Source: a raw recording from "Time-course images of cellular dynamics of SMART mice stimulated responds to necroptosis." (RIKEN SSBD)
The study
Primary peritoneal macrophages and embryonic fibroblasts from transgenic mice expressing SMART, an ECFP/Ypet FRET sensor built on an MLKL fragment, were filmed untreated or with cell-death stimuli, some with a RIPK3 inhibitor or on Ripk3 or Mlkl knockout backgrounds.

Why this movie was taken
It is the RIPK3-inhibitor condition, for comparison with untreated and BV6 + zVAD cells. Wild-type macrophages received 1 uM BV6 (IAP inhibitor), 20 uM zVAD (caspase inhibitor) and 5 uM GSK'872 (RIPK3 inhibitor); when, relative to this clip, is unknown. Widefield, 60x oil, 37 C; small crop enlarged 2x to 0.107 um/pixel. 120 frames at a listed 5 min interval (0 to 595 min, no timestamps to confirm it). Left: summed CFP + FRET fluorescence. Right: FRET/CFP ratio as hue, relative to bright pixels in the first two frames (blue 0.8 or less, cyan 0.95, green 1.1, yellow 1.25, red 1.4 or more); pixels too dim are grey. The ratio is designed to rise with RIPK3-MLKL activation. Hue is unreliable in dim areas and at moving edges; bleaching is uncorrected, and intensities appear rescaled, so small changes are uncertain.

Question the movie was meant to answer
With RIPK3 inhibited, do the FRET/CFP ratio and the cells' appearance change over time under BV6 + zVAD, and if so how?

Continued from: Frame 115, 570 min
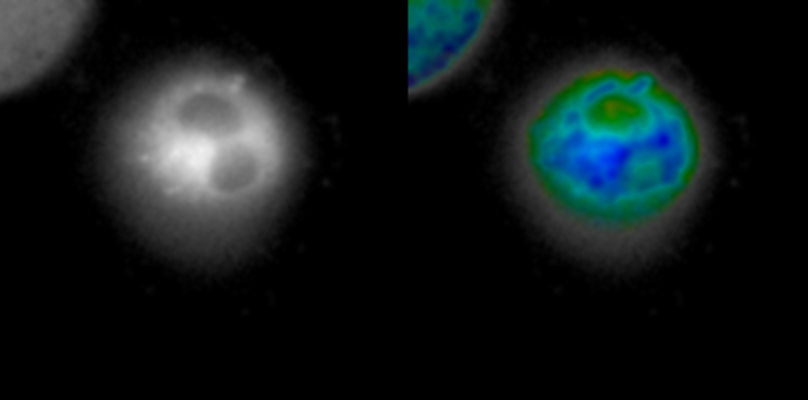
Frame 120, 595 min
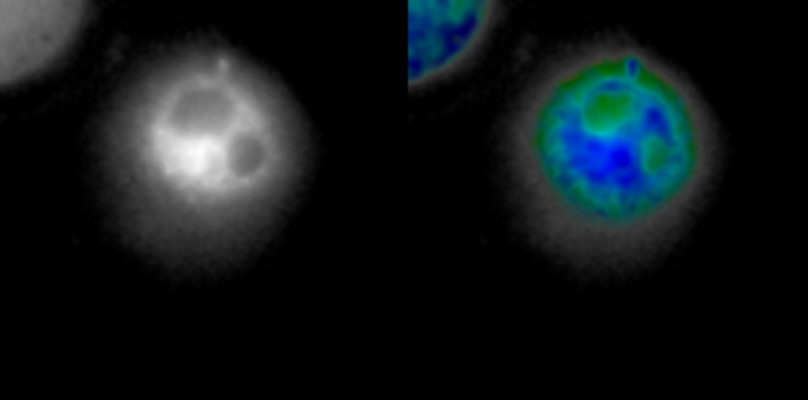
The macrophage ends the movie rounded but alive, with no sign of MLKL activation. Its body settles from a slightly wide oval to a nearly circular outline about 19-20 µm across. That is a modest redistribution of cytoplasm rather than ballooning. The smaller compartment narrows from about 6 to 5 µm without the larger enlarging much, consistent with a pliable nucleus turning or being squeezed. Both still exclude the sensor.

The surface projection resolves into two granules at 580-585 min, then one small knob farther from the body by 595 min. Because it stays small, an actin-rich protrusion carrying vesicles is likelier than an expanding bleb. Faint strands toward the neighbour at 575-580 min, perhaps retraction fibres, soon fade.

SMART's FRET/CFP ratio stays low in the bright cytoplasm, while the higher reading over the larger compartment weakens from 585 min, arguing against signalling there. An uninhibited BV6 + zVAD macrophage in the same study behaves differently: its ratio climbs by about a quarter within 35 min, its nuclear shadow fills in, and it loses most of its sensor by 65 min of its clip. Nearly 10 h without any of these steps fits GSK'872 restraining RIPK3, although one cell with unknown stimulus timing cannot prove protection.

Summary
BV6 and zVAD remove the IAP and caspase-8 brakes on RIPK1-RIPK3 signalling, and GSK'872 blocks the RIPK3 kinase step that would activate MLKL. SMART should report that activation as a rising FRET/CFP ratio.

The macrophage begins well spread. Its skirt ruffles in bursts, notably at 0-15, 120-130, 150-180, 240-270, 345-355, 420-450 and 500 min, so its actin machinery probably stays active. The thick body loses about a third of its projected area, mostly between 200 and 350 min, and then stays near that size while it shifts back and forth, elongates by 535 min and ends rounded at 595 min. These later changes trade length for width, which fits actomyosin contraction and relaxation rather than osmotic swelling. The skirt's disappearance at 535 min matches a change in background subtraction and is not evidence of retraction.

The FRET/CFP ratio in the thick cytoplasm is steady to about 165 min, then drifts down by roughly a tenth. The cell keeps its sensor throughout, without ballooning or rupture.

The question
No activation-like change appears: the cytoplasmic ratio falls from about 0.97 at 0 min to 0.90 at 295 min and 0.85-0.88 at the end. The neighbour falls too, and so do Ripk3-knockout macrophages given BV6 + zVAD, so the drift needs no change in RIPK3 activity and bleaching is a likely cause. It could mask a small rise. In a BV6 + zVAD macrophage without the inhibitor, the cell contracts, its ratio climbs from about 0.93 to 1.19 within 35 min, its nuclear shadow fills in, and it loses most of its sensor by 65 min of its clip, after which its ratio reads low. The cell here also contracts, so shape alone would not separate the two. The absent ratio rise, the two still sensor-poor compartments and the retained sensor do.

The movie answers the descriptive question clearly for this one cell, except for small ratio changes. Together with the uninhibited cell it supports protection by GSK'872, but stimulus timing and more cells are needed to establish it.

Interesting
1. Two sensor-poor compartments persist and turn together (0, 445, 510, 595 min), at 375-385 min turning while the body is nearly still. They are probably two nuclei coupled to the cytoskeleton; I am moderately confident, as nuclei in untreated macrophages look alike but vacuoles remain possible. A live DNA dye would identify them, and nocodazole or blebbistatin would test whether microtubules or myosin turn them.

2. The cell body becomes more compact while remaining sealed (200-350 min). Contraction also begins the necroptotic sequence in the uninhibited cell, so it could be an effect of BV6 or zVAD upstream of RIPK3 kinase activity, or phototoxicity, or normal macrophage behaviour; confidence is low. Untreated, single-drug and reduced-light controls, with actin and adhesion markers, would separate these.

3. Some granules read lower than nearby cytoplasm (275-300 and 485-490 min). They could be acidic lysosomes that quench YPet, or autofluorescent material; confidence is low. LysoTracker, bafilomycin and sensor-negative macrophages would test this and show whether granules bias SMART readings.

